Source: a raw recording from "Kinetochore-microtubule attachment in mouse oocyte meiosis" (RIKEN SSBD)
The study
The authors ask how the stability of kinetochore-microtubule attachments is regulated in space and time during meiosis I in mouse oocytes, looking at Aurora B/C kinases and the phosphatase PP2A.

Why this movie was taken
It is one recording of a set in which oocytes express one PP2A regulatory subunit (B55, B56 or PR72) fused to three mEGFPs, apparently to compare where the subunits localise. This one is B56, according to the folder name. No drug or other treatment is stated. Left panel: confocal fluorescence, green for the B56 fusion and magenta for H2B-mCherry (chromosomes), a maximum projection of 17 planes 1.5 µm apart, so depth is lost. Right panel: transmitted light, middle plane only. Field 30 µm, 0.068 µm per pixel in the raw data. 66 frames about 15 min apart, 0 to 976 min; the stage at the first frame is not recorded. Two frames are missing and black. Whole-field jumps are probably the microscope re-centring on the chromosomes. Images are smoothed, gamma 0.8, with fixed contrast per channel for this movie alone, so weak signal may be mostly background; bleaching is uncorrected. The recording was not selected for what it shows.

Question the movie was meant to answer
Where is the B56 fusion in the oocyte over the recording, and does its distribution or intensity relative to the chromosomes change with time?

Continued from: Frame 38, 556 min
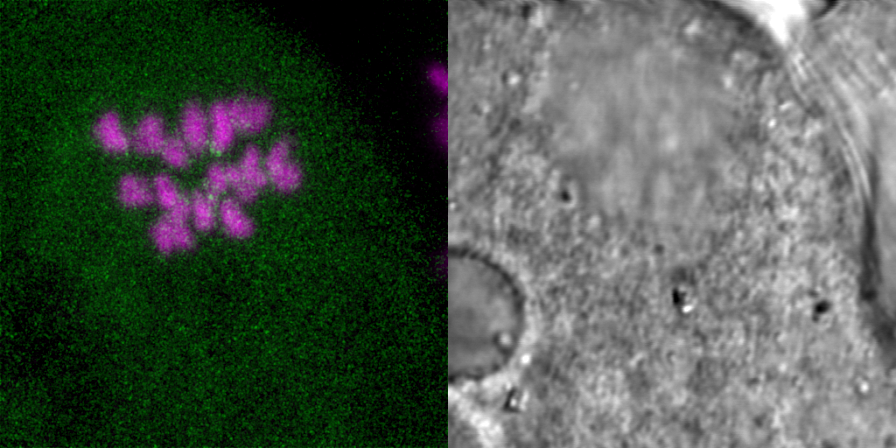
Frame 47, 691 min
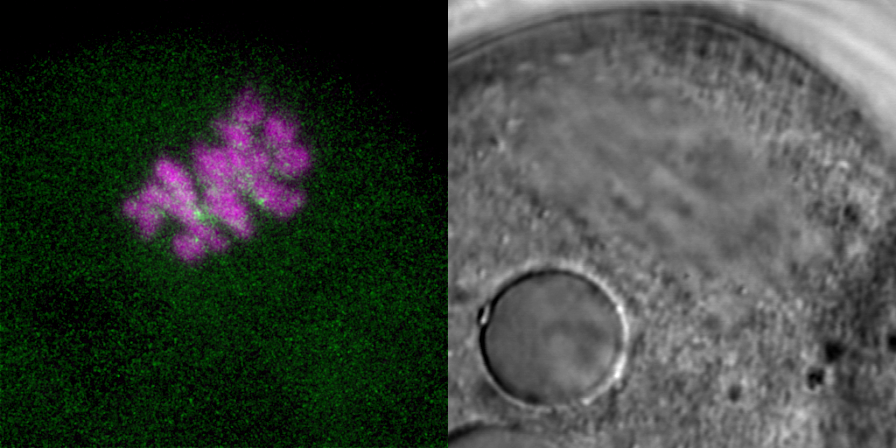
The oocyte is still working toward metaphase II, aligning its chromosomes on what is probably a bipolar spindle. By 601 min the rods had gathered into a more compact group. Since then neighbours have changed places, gaps have opened and partly closed, and the group now measures roughly 13 by 8 µm, without a tight plate. Faint streaks run along the rods through an elongated organelle-poor zone, suggesting unlabelled spindle fibres. Its axis lies roughly parallel to the nearby cortex, as in other metaphase II mouse oocytes, though whole-oocyte rotation changes the view.

B56 is loading onto the chromosomes. Their signal rises from about a third above the immediate surroundings at 556 min to more than twice by 691 min, while diffuse signal only fluctuates. Bright foci among central chromosomes, strongest around 631–676 min, grow from about five to more than a dozen. Label crossover cannot explain this, because equally bright chromosomes carried no excess early in meiosis I, and a B55 oocyte shows no such excess on aligned bivalents. Centromere or kinetochore pools are likely, since shugoshin recruits PP2A-B56 to pericentromeres in mouse meiosis I (PMC12436617), but the full-depth projection does not resolve their sites.

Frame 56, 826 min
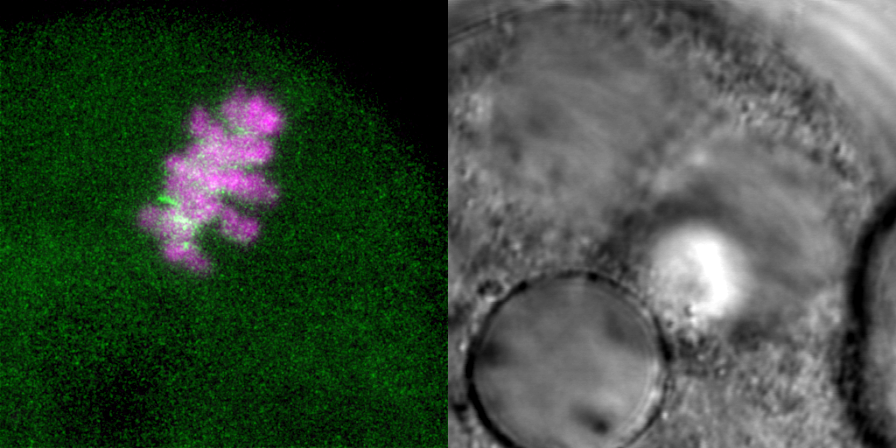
The oocyte has assembled its first plate-like metaphase II array. Chromosomes that formed a band about 6 µm thick at 691 min narrowed to 3–4 µm by 766 min and held about 4 µm through 811 min. Transmitted light shows a streaked, organelle-poor lobe on each side, strengthening the case for a bipolar spindle balancing pulls on sister kinetochores. At 826 min the core stays about 4 µm thick but rods fan out to 6–7 µm, so either attachments remain dynamic or the plate has tilted. Chromatids have not separated, consistent with metaphase II arrest, normally held by Emi2 inhibiting APC/C.

B56 now covers the whole plate at about two and a half times its surroundings, spreading over nearly as wide a band as the chromosomes. One end is brightest, and by 826 min includes a short, bright streak at the plate's edge. Centromere pools remain plausible, but the streak's shape and lopsided placement suit an aggregate too. Diffuse B56 is on average higher than in early meiosis II, with large swings.

Large, smooth, round inclusions lie beside the spindle, probably vacuoles or oil drops left by injection; the biggest coincides with a B56-poor area. Vacuoles could signal stress.

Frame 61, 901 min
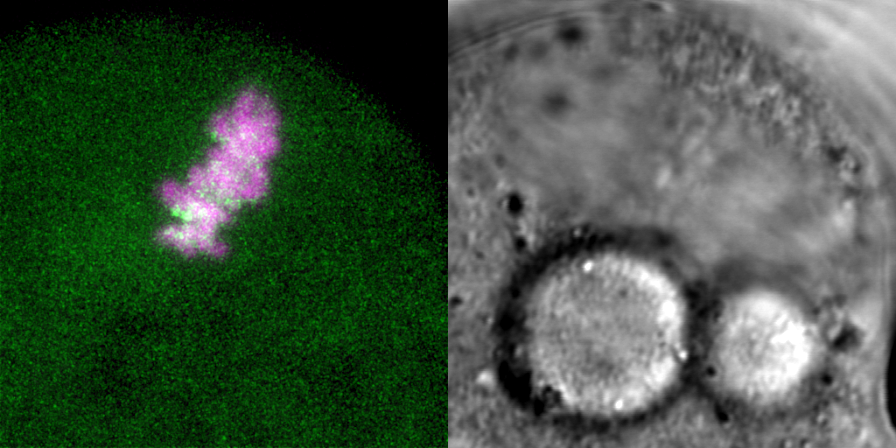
The oocyte is holding metaphase II while its plate stays mechanically active. Neighbouring chromosomes part at 841 and 856 min, then by 871 min they stack into a neat ladder of rods about 4–5 µm thick. The plate bulges again by 886 min and is about 4 µm thick along most of its length at 901 min, with one ragged end. Continual kinetochore pulling and attachment turnover on the unlabelled spindle could do this, and changing tilt could contribute. Thus the fanning at 826 min was not lasting loss of alignment. Streaked, organelle-poor lobes remain on both sides, and sister chromatids have not separated, fitting the arrest.

B56 stays loaded along the whole plate, about 2.6–2.9 times its surroundings, so the recruitment is sustained. It is strongest toward the same end, where signal is about twice that at the opposite end, but its shape there changes: the streak weakens, signal spreads over two end chromosomes at 871 min, and compact patches return by 886 min. General loading fits centromere or kinetochore pools, though the lasting asymmetry still leaves an added aggregate possible. Diffuse B56 shows no sustained change.

The round inclusions persist; their altered rims and texture may only reflect focus.

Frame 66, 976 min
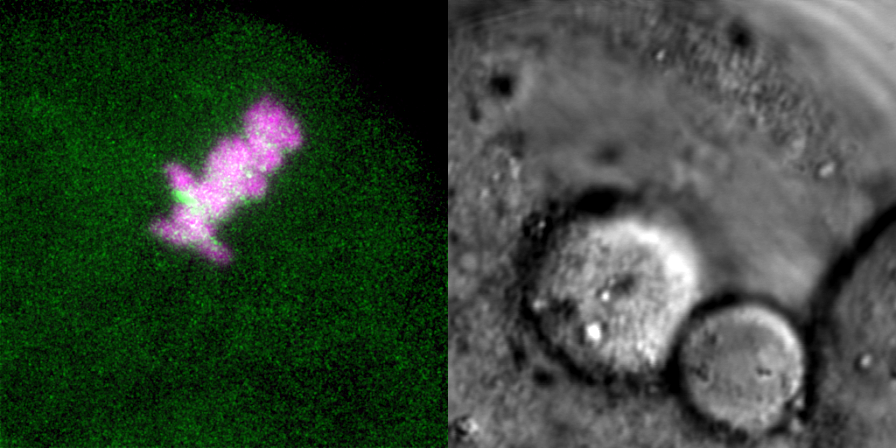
The oocyte is still in metaphase II when the recording ends, its plate loosening and tightening without sister chromatids separating. By 931 and 946 min its chromosomes fan into separate rods, widening the band to about 6 µm. By 976 min most form a band 3–4 µm thick, with a few rods projecting at one end. Attachment turnover against balanced spindle pulls could drive this cycle; the plate's tilt also changes. Streaked, organelle-poor lobes and the round inclusions persist.

B56 covers the whole plate at about three times its surroundings, its highest contrast of the recording, and stays strongest near the same end. Its bright patch dims by 916 min, then reappears at the plate's edge at 961 min and as a short streak between rods at 976 min. At metaphase II, centromeres should lie near the plate's midline, so this edge signal favours an aggregate. The rest is centred on the plate but as broad as the chromosomes, so it is either chromosome-wide or made of centromere pools blurred together by the projection. Across the recording, chromosome-associated B56 rose late in meiosis I, disappeared at anaphase I and returned more strongly in meiosis II, though it was never resolved on every chromosome.

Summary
The oocyte halves its chromosomes by resolving and orienting bivalents, separating homologues, and then holding sister chromatids together. Its nucleus broke down between 0 and 15 min, letting B56 flood the former nuclear region. Bivalents resolved and spread into a ring by 90–150 min, probably around a growing, unlabelled microtubule mass. From 180 min they turned roughly parallel, suggesting a bipolar spindle, but scattered again at 330 min and were still staggered at 390 min. Homologues had separated by 405 min, as expected once separase cleaves arm cohesin. One set went to the polar body, recognised at 465–480 min. The retained chromosomes compacted, then scattered by 511 min without rebuilding a nucleus. They formed a metaphase II plate by 766 min, which loosened and tightened until 976 min without sisters separating, consistent with arrest. B56-PP2A is known to protect centromeric cohesin and is thought to stabilise attachments, but this movie does not test either role.

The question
The movie answers this largely. B56 is kept out of the nucleus at 0 min, exceeds the cytoplasm two- to threefold in the former nuclear area at 15 min, and is even by 30 min. No convincing chromosome foci appear through 225 min. From 255 min foci appear on bivalents, about a dozen by 345–375 min, with signal up to about a third above the surroundings. They vanish at anaphase (405 min) although diffuse signal is unchanged, and chromosomes show no excess at 435–465 min. B56 then returns: about a third above the surroundings at 526–556 min, more than twofold by 691 min, and about threefold over the whole plate at 976 min. Other B56 oocytes also gain chromosome signal in meiosis II; the B55 and PR72 oocytes examined show no such excess on aligned bivalents, so label crossover is unlikely. Exact centromere or kinetochore localisation is unproven. Diffuse B56 swings widely but averages about twice as high late as early; changed depth or spindle position could contribute.

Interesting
1. Homologues separated about 6.5 h after nuclear breakdown, with no tight plate seen; bivalents were staggered at 390 min. The oocyte checkpoint responds weakly to a few misaligned chromosomes (PMC3898714), or excess B56 may stabilise attachments early. The stagger is fairly certain, its cause is not, and alignment between frames was possible. Test: one-minute imaging with kinetochore and Mad2 markers, comparing uninjected and B56-expressing oocytes.

2. Chromosome-associated B56 is lost at anaphase I and reloaded in meiosis II, paralleling Sgo2 (PMC12436617). The cycle is fairly certain, Sgo2 dependence is not. The brightest late patch stays toward one plate end and reaches its edge at 976 min; I moderately favour an aggregate added to general loading. Test: colocalise with CENP-C and shugoshin, photobleach, and compare a shugoshin-binding mutant.

3. A very bright B56 body appears after anaphase I (420 min), ring-like at 435 min, and lies at the oocyte–polar body boundary at 496–541 min. In a sibling B56 oocyte a B56 band forms between separating homologues and a compact bright body follows. I favour B56 at the midzone and midbody; its formation was not seen here, and overexpression could exaggerate it. Test: image with a midbody marker such as MKLP1 and with endogenous B56.

